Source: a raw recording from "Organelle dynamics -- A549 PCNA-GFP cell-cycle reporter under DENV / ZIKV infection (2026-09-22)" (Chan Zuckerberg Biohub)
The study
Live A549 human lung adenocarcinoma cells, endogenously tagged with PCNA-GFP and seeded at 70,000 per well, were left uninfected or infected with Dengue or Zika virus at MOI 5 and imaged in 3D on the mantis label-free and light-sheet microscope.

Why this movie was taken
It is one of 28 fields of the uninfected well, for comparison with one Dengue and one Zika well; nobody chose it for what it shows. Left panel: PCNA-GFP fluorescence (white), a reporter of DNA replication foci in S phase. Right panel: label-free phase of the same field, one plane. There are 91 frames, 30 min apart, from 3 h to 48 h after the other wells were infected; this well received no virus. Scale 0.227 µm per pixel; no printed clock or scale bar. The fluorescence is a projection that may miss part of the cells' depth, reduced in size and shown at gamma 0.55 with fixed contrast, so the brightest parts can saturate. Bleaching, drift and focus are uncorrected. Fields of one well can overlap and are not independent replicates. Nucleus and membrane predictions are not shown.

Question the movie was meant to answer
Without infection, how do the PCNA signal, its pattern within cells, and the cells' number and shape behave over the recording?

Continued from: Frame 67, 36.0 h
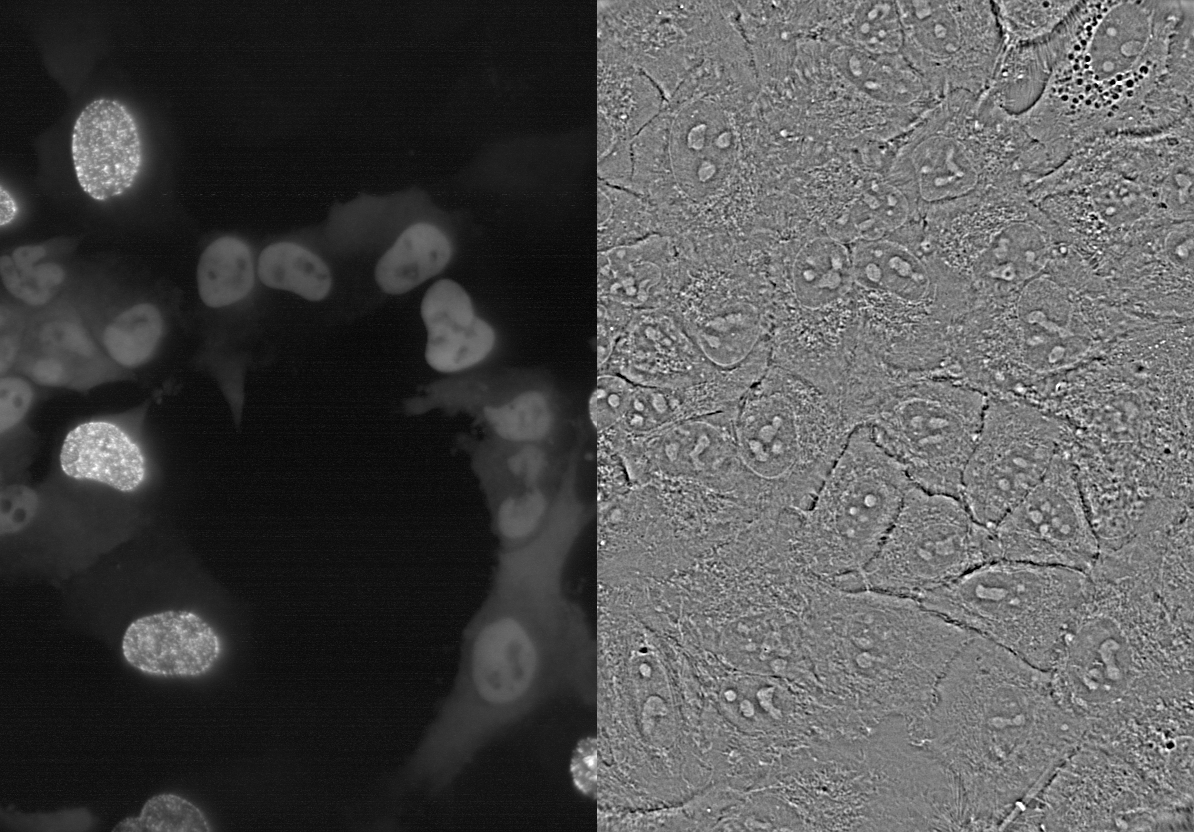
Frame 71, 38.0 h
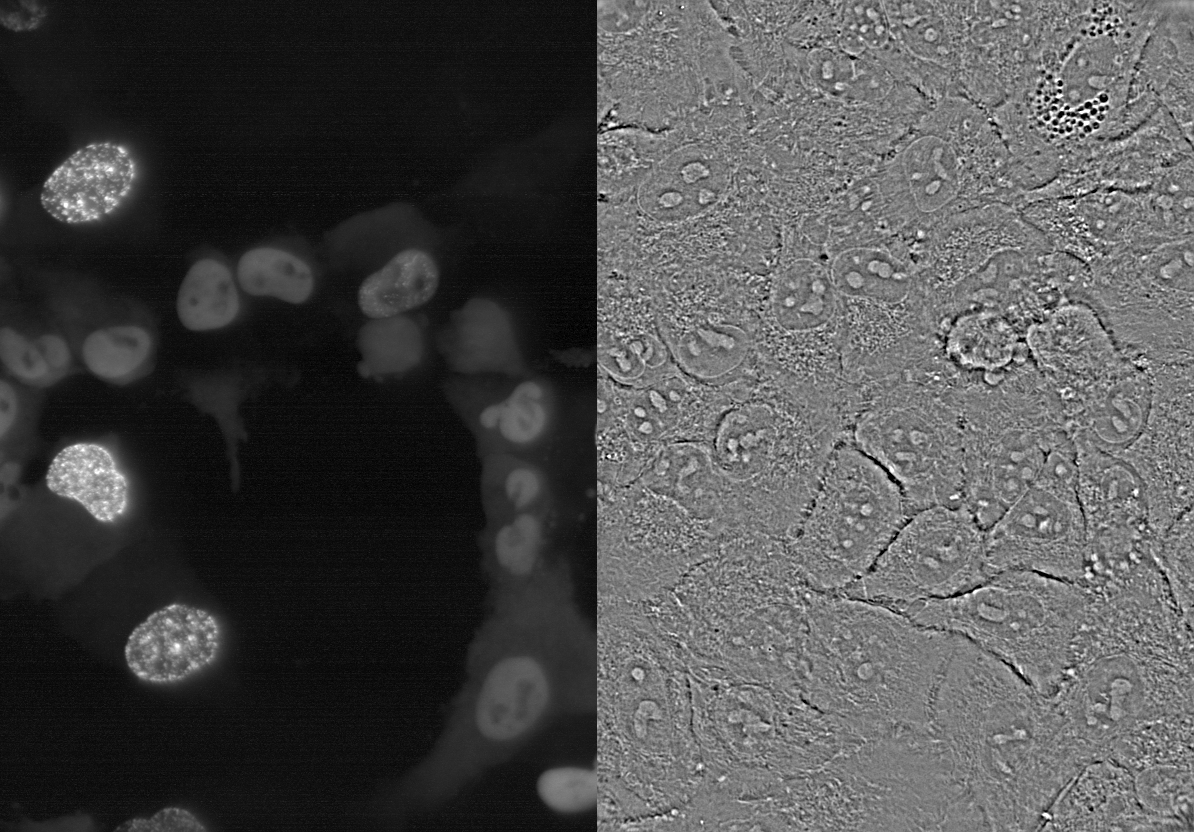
The last of the notched pair divides. Its lobed nucleus, smooth since 35.5 h, holds PCNA until 37.0 h. By 37.5 h PCNA fills a contracted, diamond-shaped cell with no nuclear outline, so the envelope has broken down after about 2 h in G2. Two blebbing daughters have separated by 38.0 h.

The neighbouring smooth nucleus gains fine foci between 37.5 and 38.0 h, marking S-phase entry. It is a daughter of the upper central cell, born at 29.5 h, so its G1 lasted about 8.5 h, longer than its mother's 4.5 h; its sister stays smooth. At the lower-right edge, a late-S nucleus still has clusters at 37.0 h but is smooth by 37.5 h, entering G2.

The topmost nucleus coarsens its foci into brighter separate clusters and the lower-left one brightens in central patches, consistent with later-replicating domains; the lobed left nucleus changes little. The lower notched cell's daughters keep irregular nuclei, so the pieces have not fused.

The newest daughters' nuclei sharpen as PCNA fades from their cytoplasm. At the upper-left edge a PCNA-dim cell retracts, blebs at 37.5 h and reflattens, probably dividing. The upper-right cell keeps its perinuclear granules, perhaps lipid droplets.

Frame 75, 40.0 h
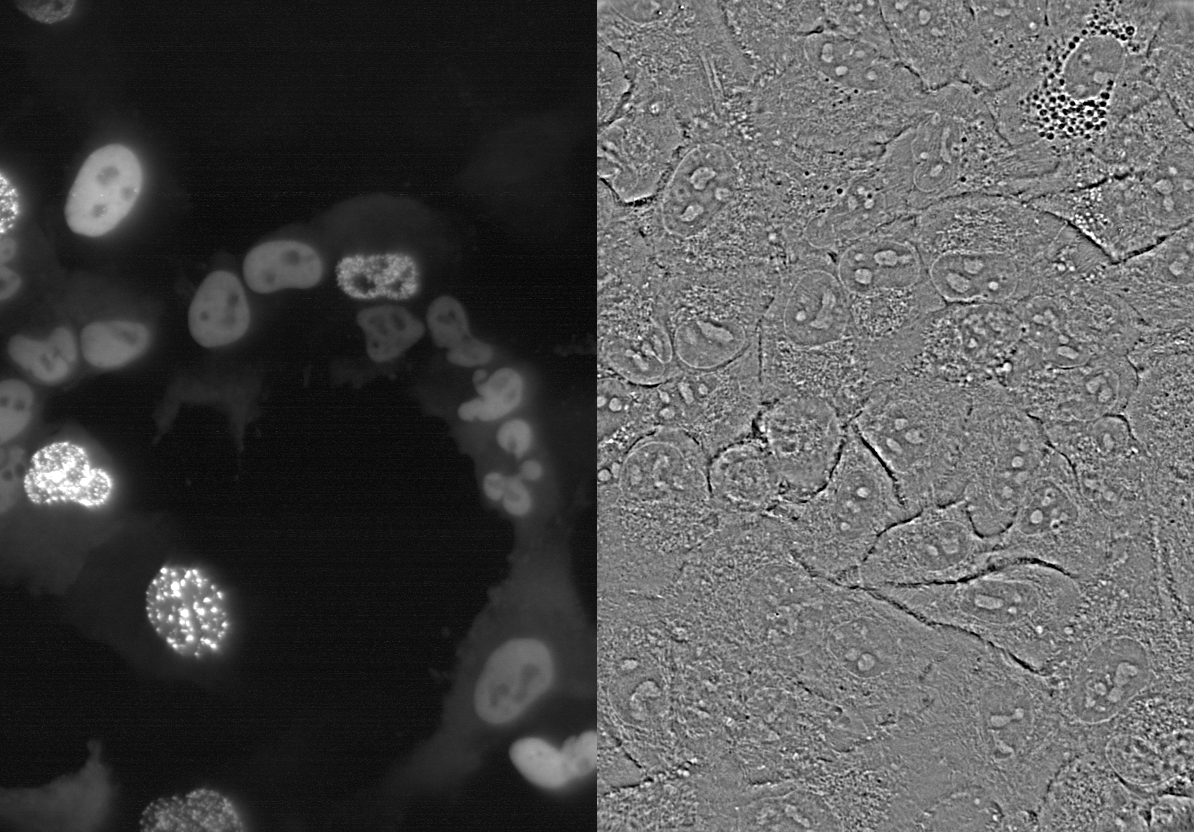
The topmost nucleus finishes DNA replication abruptly: large, separate PCNA foci persist at 39.5 h, but it is smooth and bright around its nucleoli by 40.0 h. Its S phase lasted about 16.5 h, close to the notched pair's, and it is now in G2. The lower-left nucleus approaches the same point, its foci thinning to sharp, isolated clusters. The lobed left nucleus, in S for about 11 h, forms larger clusters as it bulges into a side lobe. The newest S-phase nucleus goes the other way, its faint early foci becoming dense and bright as more clamps load.

The diamond-shaped cell's daughters flatten by 38.5–39.0 h. PCNA concentrates in their nuclei within an hour and nucleoli reappear. The nuclei of the lower notched cell's daughters, irregular since they re-formed at 35.5–36.0 h, become still more lobed yet stay smooth. An earlier segregation error is likely, though mechanical load could add to it.

A PCNA-dim cell rounds by 39.0 h, splits by 39.5 h and its daughters respread. Another at lower left is round at 39.0 h and flat by 39.5 h, probably after dividing.

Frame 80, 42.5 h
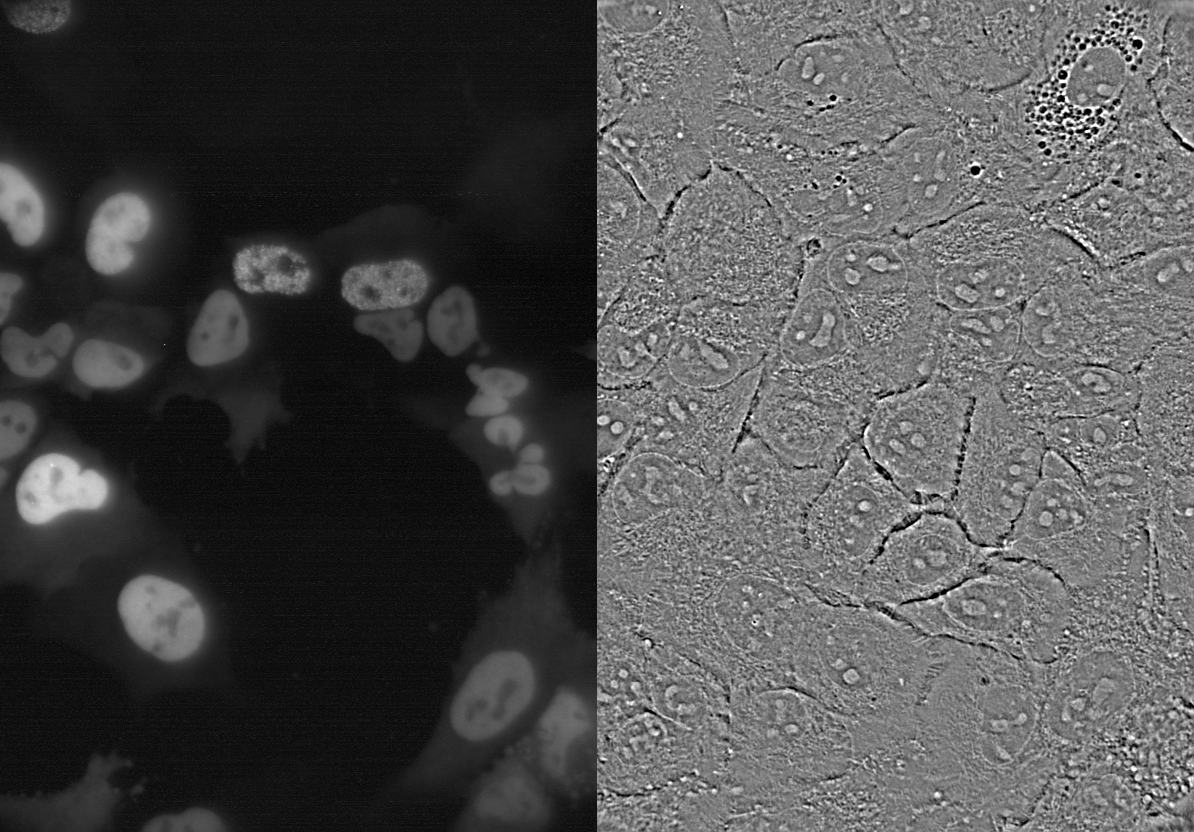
A cluster of cells finishes DNA replication. The lower-left nucleus loses its isolated PCNA foci by 40.5 h, about 17 h after entry, and the left-edge and bottom-edge nuclei are smooth by 41.5 h. The lobed left nucleus goes from a few large clusters at 41.5 h to almost smooth by 42.0 h. Its S phase lasted about 13 h. The lobed and lower-left nuclei are the heart-shaped cell's two daughters: they entered S about 5.5 h apart but finish only 1.5 h apart, because the late starter replicated faster.

One smooth central nucleus enters S phase: faint foci at 41.0 h become dense by 41.5 h, about 3 h after its sister. Born at 29.5 h, it spent about 11.5 h in G1. The other central pair, born at 31.0 h, is still smooth.

The lower-right G2 cell is round and PCNA-filled at 40.5 h and has split by 41.0 h, after about 3 h in G2. The topmost nucleus indents and its nucleolar gaps blur by 42.5 h, perhaps in prophase. A PCNA-dim left-edge cell rounds at 41.0 h and reflattens, probably dividing.

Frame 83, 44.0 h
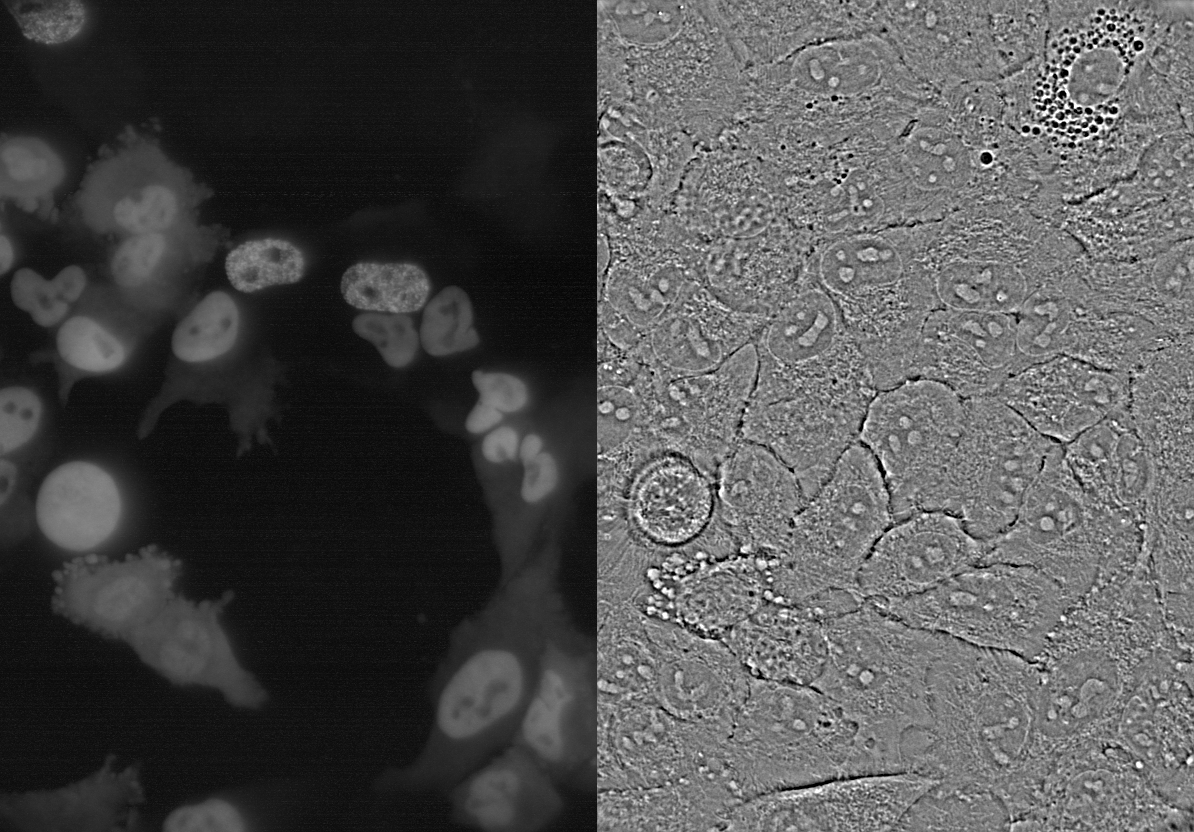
The group that left S phase together now enters mitosis together. The topmost cell was indeed nearing mitosis: it is round and PCNA-filled at 43.0 h, so its envelope has broken down about 3 h after it became smooth. It has two blebbing daughters by 43.5 h, whose nuclei sharpen by 44.0 h as import continues. The lower-left cell follows, round at 43.5 h and split by 44.0 h after about 3 h in G2, its daughters' nuclei still blurred by cytoplasmic PCNA.

Its sister, the lobed left nucleus, keeps its PCNA and its nucleolar gaps at 43.5 h, but by 44.0 h its cell is a smooth, PCNA-filled sphere, about 2 h after replication ended. The two sisters thus reach mitosis within half an hour of each other despite entering S 5.5 h apart. The left-edge nucleus dims abruptly by 43.5 h with PCNA around it, so that cell probably divided too, with a sister hidden or out of view.

The two central S-phase nuclei keep dense, fine foci, so replication continues there without a clear pattern change.

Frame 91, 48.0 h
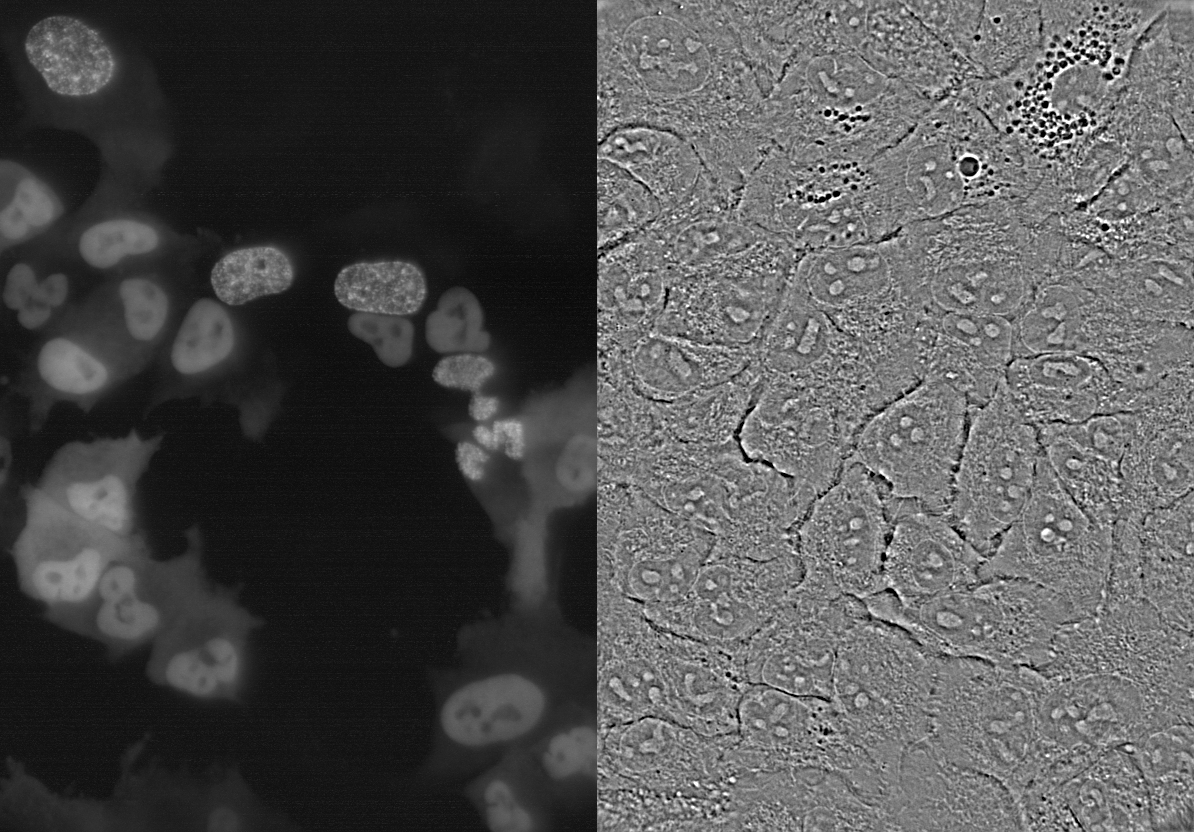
The lobed left cell completes mitosis: its sphere splits into two blebbing daughters by 44.5 h, half an hour after its sister's. They are spread by 45.5 h, and PCNA sharpens in their nuclei by 48.0 h while much remains cytoplasmic. The bottom-edge cell rounds at 44.5 h, about 3 h after replication ended, and reflattens by 45.5 h, probably dividing. A PCNA-filled cell also spreads in from the right edge from 44.5 h, and its nucleus is visible by 47.0 h, probably a new daughter.

The lobed, fragmented nuclei along the right enter S phase about 10 h after their cells were born at 35.0 h. The upper daughter's lobes gain foci by 45.0 h, and the three bodies of the lower daughter follow by 45.5 h. Their odd shape does not block replication, and a shared cytoplasm could synchronise the pieces.

The two central nuclei remain in S, roughly 7 and 10 h after entry, with somewhat brighter, more distinct foci; the upper-left nucleus is also replicating. The topmost cell's daughters lose their blebs and keep smooth PCNA, consistent with G1. The central pair born at 31.0 h and a lower-right daughter born at 32.0 h are still smooth after 16–17 h, so long G1 or quiescence is possible there. The uninfected population ends crowded and mostly still cycling, without widespread death.

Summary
PCNA-GFP follows these unsynchronised A549 cells through repeated cycles. Smooth nuclear PCNA gathers into foci as clamps load at S-phase entry (two central nuclei by 11.5 h, upper notched nucleus at 19.0 h, topmost at 23.5 h). Rims and larger clusters follow as later-replicating chromatin is copied. The foci then vanish within about 0.5–1 h (lower-right nucleus 24.5–25.0 h, topmost 39.5–40.0 h). S phases followed from entry to finish lasted about 13–17.5 h, G2 about 1.5–3 h with one of 6 h, and G1s that ended in S about 4.5–13.5 h. At mitosis, cells round and PCNA fills them as the envelope breaks down. Blebbing daughters then flatten, and PCNA returns to their nuclei, sometimes over many hours. Divisions recur throughout, with clusters around 29–36 h and 43–45 h. Spreading and division fill the open substrate, closing the last crescent by 26.0 h. An abnormal left cell that rounded at 5.5 h recovered slowly; its nuclei stayed smooth until at least 27 h, after which they cannot be told apart at the edge of view. The lobed nucleus that replicated at 29–42 h is instead the heart-shaped cell's daughter.

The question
The movie answers this clearly for pattern and shape, partly for number and intensity. PCNA cycles through smooth, focal and mitotic states, best shown by the topmost nucleus (smooth 23.0 h, focal 23.5–39.5 h, smooth 40.0 h, mitotic 43.0 h, daughters 43.5 h). Its fine-scale PCNA contrast, relative to the nuclear mean, is 0.09 before entry, 0.24 soon after, 0.15 as foci become even, 0.40 in late S and 0.07 in G2. Spread cells become smaller and crowded (3.0, 26.5, 48.0 h), and visibly tagged nuclei rise from about seven to over twenty, though migration contributes. No widespread death appears, and most lines keep cycling; three nuclei born at 31–32 h are still smooth at 48 h, longer than any completed G1. Individual nuclei dim after division and brighten again, but uncorrected bleaching and projection prevent an absolute intensity trend. Many dividing cells are PCNA-dim, so fluorescence describes only part of the population. One field cannot establish a difference from infected wells.

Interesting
1. G1 varied more than S. Two central sisters took about 4.5 h, the notched sisters 11 and 13.5 h, the heart-shaped cell's daughters 6 and 11.5 h. Yet those last two divided within half an hour, because the late starter's S lasted 13 h against 17 h. Compensation or chance could explain this; in other cell types, sister differences in one phase do not predict another [PMC6423720]. The three long-smooth nuclei may be quiescent: about 21% of A549 cells lowered CDK2 activity after mitosis in a p21-dependent way [PMC11876327]. The times are fairly sure, the causes unknown. Track many sister pairs with a CDK2 or p21 reporter, at low and high density and reduced light.

2. Lobed, fragmented nuclei along the right belong to two sisters born at 35.0 h. They re-formed in irregular pieces by 36.0 h and began S phase nearly together at 45.0–45.5 h. Faulty segregation is the likely origin, with pieces sharing one cytoplasm replicating together. Lineage is fairly sure, cause uncertain. Track them in 3D with a DNA and membrane dye, and stain lamin and centromeres.

3. Dark perinuclear granules, visible in one upper-right cell from about 26 h and larger and denser by 36 h, appear in more cells by 48.0 h. Dark phase material also rose about threefold in two other fields of this well, though that measure includes cell borders. They may be lipid droplets accumulating with crowding or nutrient depletion. The increase is moderately sure, identity a guess. Stain with BODIPY and vary density and medium. Dengue and Zika viruses exploit lipid droplets [PMC7662613], so this background matters for comparison.

